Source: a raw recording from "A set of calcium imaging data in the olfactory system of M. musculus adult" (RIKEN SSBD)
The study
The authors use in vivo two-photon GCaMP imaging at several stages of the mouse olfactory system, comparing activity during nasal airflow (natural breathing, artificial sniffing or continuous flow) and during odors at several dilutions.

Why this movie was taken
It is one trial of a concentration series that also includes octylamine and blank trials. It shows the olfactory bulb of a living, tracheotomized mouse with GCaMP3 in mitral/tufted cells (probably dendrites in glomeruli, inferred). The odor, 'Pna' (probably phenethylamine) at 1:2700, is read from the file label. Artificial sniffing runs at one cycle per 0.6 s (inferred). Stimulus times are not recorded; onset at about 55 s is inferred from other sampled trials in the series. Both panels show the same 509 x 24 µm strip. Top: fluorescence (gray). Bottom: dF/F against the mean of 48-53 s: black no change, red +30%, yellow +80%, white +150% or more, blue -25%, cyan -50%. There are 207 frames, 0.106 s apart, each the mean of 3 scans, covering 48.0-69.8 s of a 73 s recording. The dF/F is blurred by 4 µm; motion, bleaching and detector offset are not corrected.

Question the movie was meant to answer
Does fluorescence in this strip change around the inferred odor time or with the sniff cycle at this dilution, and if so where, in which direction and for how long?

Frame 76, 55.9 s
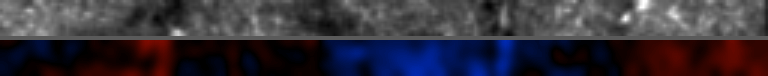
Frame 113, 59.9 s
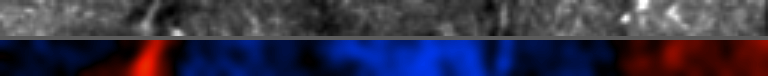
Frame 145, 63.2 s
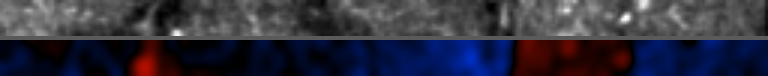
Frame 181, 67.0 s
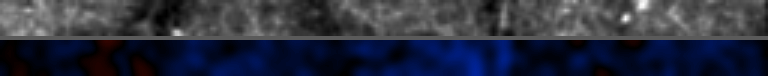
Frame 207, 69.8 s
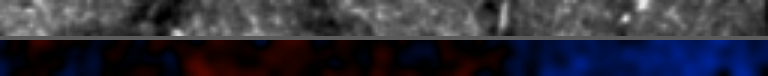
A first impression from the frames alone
Late excitation confined to one territory, with a sharp edge at the upright process. This territory is mildly low during the odor, turns positive at about 61.6 s and stays about 10% up until about 66.7 s. The middle tuft and the upright process directly beside it are still below rest, and the far right falls below rest. The opposite signs meet at one side of the upright process and hold that edge for eight sniffs, so a separate glomerular unit is more likely than a spreading signal or a flow change common to the strip. According to the notes, onset is later here than at 1:300 and is early in the blank. That ordering suggests odor delays or masks an airflow or valve response in this glomerulus, rather than creating a simple off-response. The mechanism is inference.

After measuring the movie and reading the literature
One glomerulus brightens just when odor ends
In one recording from the smell centre of a mouse brain, one sharply bounded patch that stayed quiet during a weak odor brightened slightly as the odor apparently ended and stayed up for about five seconds, probably an ordinary after-response, and only a little larger than that patch's own spontaneous ups and downs.

The decisive tests, repeats at this dilution and varied odor duration, could not be run: each condition has one trial, and stimulus times are not recorded. The cause is therefore untested.

What is seen is sound. A patch beyond the upright process is a separate functional unit, probably one glomerulus: pre-odor fluctuations alone place its borders at the same pixels in 5 of 5 movies. In this weak-Pna trial it steps up about 10% at 61.65 s, averages about 6% above rest for some 8.5 sniffs and steps down at 66.8 s, while the middle and process remain below rest for most of that time. The sign flips within about 4-10 µm.

The step coincides with recovery of the suppressed middle and collapse of the excited right side, so odor end is the likely trigger. A shared airflow effect is unlikely: the blank's middle recovers at the same time, but its patch does not rise.

Results that go against an off-response: it occurs in 1 of 5 movies. The low level before the step was already present before odor, so little suppression of this patch is measured. The patch steps up and down spontaneously to similar levels, only the first three seconds exceed its pre-odor range, and steps of 6% or more came three times in 22 pre-odor seconds, though none reached 9%. Chance remains the serious rival.

The proposed masking of an airflow response is not supported. Its ordering of onsets is right: blank 55.7 s, 1:300 59 s, 1:2700 61.65 s. But the 1:300 rise is about 47%, over three times the blank's 13%, so it is odor-driven; the stronger Pna shortens the delay; octylamine shows no delay in 2 of 2 trials; and the blank's rise has largely faded by 59-61 s.

Could processing produce it? Averaging three scans cannot make a five-second step. The 4 µm blur widens rather than sharpens the edge, and the step is visible in all 8 sub-blocks of the lightly smoothed gray panel. The 48-53 s baseline mixes a high and a low state, which shifts the zero by a few percent but not the step. The excerpt ends at 69.8 s, after the fall. Small z motion is not excluded.

The nearest opened paper, PMC13066794, reports OFF responses in mouse mitral/tufted glomeruli; PMC3578271 reports them in glomerular regions. The likely source paper was not reachable. What is left as new is a possible shift, in one glomerulus, from late ON to OFF as Pna is diluted, on one trial each.

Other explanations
1. Spontaneous glomerulus-wide high state that chanced to begin at odor end (about 28%). For: the patch stepped +6.6 at 49.8 s and -7.7 at 51.8 s before odor, to similar levels (+4.1 against +5.8); 3 steps of 6% or more, either direction, in 22 pre-odor s, so a moderate step within half a second of any moment is not rare. Against: none reached 9%; timing matches two other regions.
2. Odor delays or masks an airflow/valve response, the first reader's reading (about 8%). Tested against 5 movies, one per condition. For: blank rises early (step 55.7 s, mean +13% at 55.5-57 s); onset is indeed blank, then 1:300 (59 s), then 1:2700 (61.65 s). Against: the 1:300 rise is about 47%, over 3 times the blank's, so odor-driven; the stronger Pna has the shorter delay; octylamine is undelayed in 2 of 2; the blank response is mostly gone by 59-61 s (+5%).
3. Shared flow, haemodynamic, motion or focus change (about 6%). Against: x and y shift 0 px, sign flip over about 4-10 µm, no rise at blank end. A small z shift is not excluded.
4. Processing (about 3%). See full report.

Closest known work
Nearest: PMC13066794 (opened, excerpts). Two-photon imaging of M/T dendrites in mouse glomeruli: distinct glomeruli respond after odor offset for seconds, ON and OFF patterns are anticorrelated, rebound after suppression is mentioned, release of inhibition is suggested; phenylethylamine is in its reagent list. Same: OFF excitation of a glomerulus beside others changing oppositely. Differs: fixed concentrations; scaling with concentration is stated as untested. What is left as new: only the one-trial-per-dilution shift from late ON to OFF.
PMC3578271 (opened, excerpts): OFF responses in juxtaglomerular neurons and in 2% of responding glomerular regions, verified by varying duration. Differs: dye loading, not M/T specific.
PMC8059884 (opened, excerpts): glutamate input to M/T cells can facilitate, be suppressed, or decay slowly after odor. Differs: the excerpts show no off-only case.
PMC11908152 (opened, excerpts): M/T glomeruli that turn from suppression to excitation as concentration rises. Differs: response sign, not offset timing.
PMC5890244 (opened, one passage): sister M/T cells; no odor-offset result found in it.
PMC6597857 (not opened; abstract opening only): artificial-inhalation dynamics.

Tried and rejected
Lateral motion: x and y shift 0 px. Saturation: negligible. Gray-derived amplitudes: inflated, replaced by colour decoding. Common offset signal: the blank territory does not rise. Suppression of this patch by odor: mostly a pre-odor level. Dilution-ordered masking: against it, amplitude and octylamine. Seeking the borders with whole-movie correlations fails on the right for both octylamine trials, where neighbours are co-driven; pre-odor correlations work in 5 of 5. Opening trial 9 (possible intermediate dilution) was refused.

